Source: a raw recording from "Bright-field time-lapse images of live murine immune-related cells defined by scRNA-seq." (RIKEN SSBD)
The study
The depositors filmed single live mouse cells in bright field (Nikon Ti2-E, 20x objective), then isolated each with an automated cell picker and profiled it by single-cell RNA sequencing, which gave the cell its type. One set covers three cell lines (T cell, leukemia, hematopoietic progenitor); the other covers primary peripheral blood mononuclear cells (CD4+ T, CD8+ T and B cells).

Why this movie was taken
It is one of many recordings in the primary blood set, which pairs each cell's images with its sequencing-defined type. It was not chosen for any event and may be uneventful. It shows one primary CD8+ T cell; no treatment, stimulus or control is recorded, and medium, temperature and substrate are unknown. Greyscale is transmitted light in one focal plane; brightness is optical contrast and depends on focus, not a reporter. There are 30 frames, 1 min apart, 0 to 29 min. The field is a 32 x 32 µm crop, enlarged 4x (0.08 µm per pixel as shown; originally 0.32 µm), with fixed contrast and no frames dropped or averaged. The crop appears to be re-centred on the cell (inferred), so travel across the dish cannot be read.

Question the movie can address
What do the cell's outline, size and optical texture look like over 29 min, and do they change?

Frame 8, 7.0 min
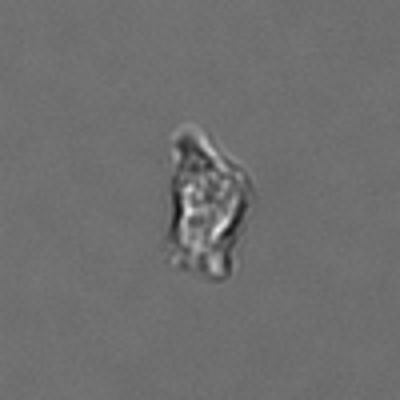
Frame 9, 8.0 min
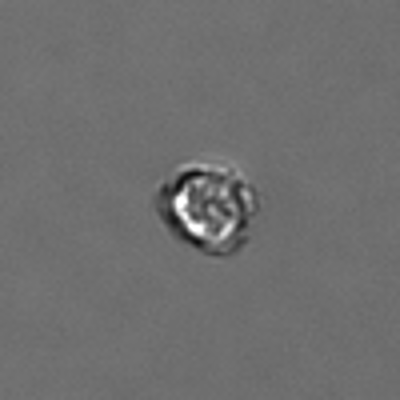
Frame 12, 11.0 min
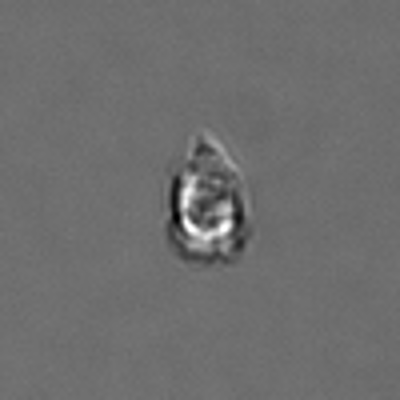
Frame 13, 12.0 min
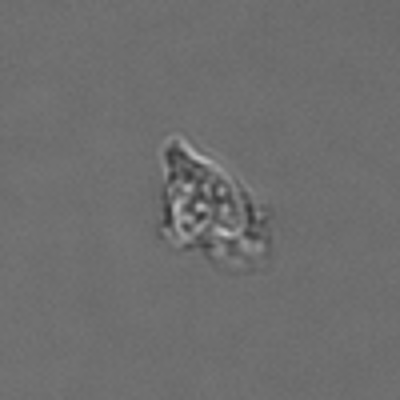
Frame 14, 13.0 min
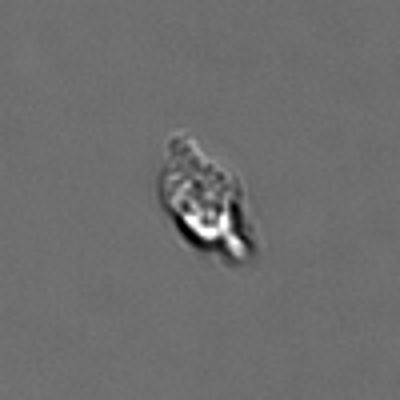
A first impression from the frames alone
Narrow end keeps returning to the same compass direction, even after the cell rounds up. The notes call polarity brief, but this compares neighbouring frames. Across the movie, the narrow, dark-tipped end points into roughly the same quarter of the dish (by eye, within about 40-45 degrees of one direction) at 7, 10-13, 15-19 and 25-28 min, and the remnant knob at 29 min lies on that side too. The direction returns after the 8-9 min rounding, after the 14 min excursion and, less promptly, after the 20-24 min disruption. Inference: a memory of direction may outlast the shape. Candidates are a fixed adhesion point, a retained uropod or centrosome axis, or an external cue such as flow, a gradient or a neighbour outside the crop. A lasting axis under a wobbling outline would differ from repeated random repolarisation. Against this, the angles are by eye, serially correlated and depend on which end is called narrow. The wedge also pointed roughly the opposite way at 1-3 min.

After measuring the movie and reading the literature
T cell's narrow tail points back along travel
In this one T cell the narrow end does keep pointing the same way, but mostly because the cell travels in the opposite direction with that end behind it as a tail (22 of 26 frames), so no separate memory of direction is needed to explain it.

The first reader saw this CD8 T cell's narrow end return to one compass direction and suggested a memory of direction that outlasts the shape. The clustering is real in the frames named; a separate memory is not needed, and could not be tested.

I scored the narrow end in shuffled, rotated and mirrored frames, though I had seen the movie before. From frame 8 on it points near 108 degrees, just left of up, R = 0.74 against 0.32 for a random walk with the same steps. The window was picked after the fact; over the whole movie the clear frames alone do not beat that null (p = 0.12), and an automatic measure clusters less.

The missing piece was travel. The record assumes it is lost because the crop follows the cell, but faint fixed background texture recovers all 29 steps. The cell moved up for about three minutes, turned, then went over 200 um down and to the right. The narrow end is at the back: within 45 degrees of the rear in 22 of 26 scored frames and 17 of 18 clear ones. Two automatic outline measures agree in 20 and 19 of 25 frames.

The useful frames are those that break the compass rule. While the cell climbed, the tail pointed down in frames 2 and 4. When it veered right at frames 21-22 the tail was on the left; when it turned down again the tail was back on top. Three ambiguous frames show the opposite, and one clear slow frame is sideways. Finer covariation of tail and heading is only suggestive. Seen: a narrow end that trails. Inferred: that it is a uropod, the known rear structure.

The rule is not general here. Of three polarised cells, this one and plate7_3 follow it; plate8_15, which wanders, does not (clear frames 1 of 5 rear, 3 of 5 front).

Why that heading? Two of three round cells in other movies move in nearly the same direction at 7-9 um/min, as does plate7_3, while plate6_46 and plate8_15 show little net drift. Fluid drift, tilt and stage drift cannot be separated, because the texture may be fixed to the camera. Subtracting one round cell's drift leaves 19 of 26 frames rearward, and the early upward run opposed that drift, which favours active movement without proving it.

After a rounding the tail reappears once the cell resumes its heading. Whether the rear site itself survives rounding remains open: one cell, about three roundings, one-minute frames.

Neither projection nor averaging was used, and the crop only shifts. For this dataset, directions should be read together with the recovered path and its common drift.

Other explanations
1. Common bias (fluid drift, dish tilt or stage drift) setting the shared direction: about 60% as a contributor, compatible with the best explanation. For: 2 of 3 round cells move at median 8.6 and 7.0 um/min towards -71 and -55 deg, directionality 0.98 and 0.92, and plate7_3 at -78. Against: plate6_46 moves 1.9 um/min and plate8_15 has almost no net drift. Subtracting plate8_33 drift leaves 19/26 rear (17/18 clear), but that drift comes from another crop, possibly not filmed at the same time.

2. Passive orientation by drag or wind-vane steering: about 12%. Fits the late frames; poorly fits the early upward run with the tip down. No flow measurement exists.

3. Internal directional memory across rounding: about 10%. At f8-10 the cell paused (1.4 um/min) and then took up the later main heading, so heading persistence is enough; but tip memory and heading memory cannot be separated with about three roundings. Before f8 the tip was elsewhere.

4. Fixed adhesion point: less than 3% if the path is sample travel (over 200 um); weaker exclusion if stage drift dominates.

5. Serial correlation or chance: about 5% for frames 8-30; higher for the whole movie.

6. Optical or crop artefact: less than 3%. Outline-based measures agree and the crop does not rotate.

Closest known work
Nearest: PMC9090490 (opened, passages): primary mouse cytotoxic T cells in collagen, no chemoattractant; run-and-stop migration, the uropod as rear landmark, the rear still identifiable by smoothness and stationarity when the uropod vanishes. Same: rear tail, pauses with tail loss. Differs: 3D, seconds-scale.

PMC2808253 (opened, passages): rear uropod and microtubule-dependent migratory persistence; CCRF-CEM cells with chemokine on ICAM-1.

PMC10651737 (opened, passages): review; T cells orient up or down flow, proposed passive wind-vane uropod. Bears on the shared direction; flow was applied there, none is recorded here.

PMC8058417 (opened, passages): front/rear adhesion differences under flow; T cells swimming near an antifouling surface.

PMC6527389 (not opened, abstract): CD4 T cells go upstream on ICAM-1, downstream on VCAM-1.

Left as new: nothing biological; only the dataset-specific point that travel and a common drift can be read from the crops.

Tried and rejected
Outline skewness to choose the narrow end: often below 0.1 and flips in two-ended frames. Farthest outline point: good here (20/25 rear), mixed in plate7_3 (14 rear, 8 front of 25), opposite in plate8_15 (5 rear, 10 front of 16). Automatic narrower end: 19/25 here, 16/25 plate7_3, 6/16 plate8_15. Alignment with the NEXT step: weaker (0.47; 16/26; circular-shift p 0.115), so the tip reports the step just made, but this lag difference was not itself tested. Plain permutation p values ignore serial correlation and are not relied on. Cross-movie velocity correlation found no clear common jitter; movies may not be simultaneous. Plate8_33 and plate3_47 backgrounds overlap (65 hits, median constant offset, MAD 0), so the texture is camera-fixed or they share a dish; the path may be in camera rather than dish coordinates.

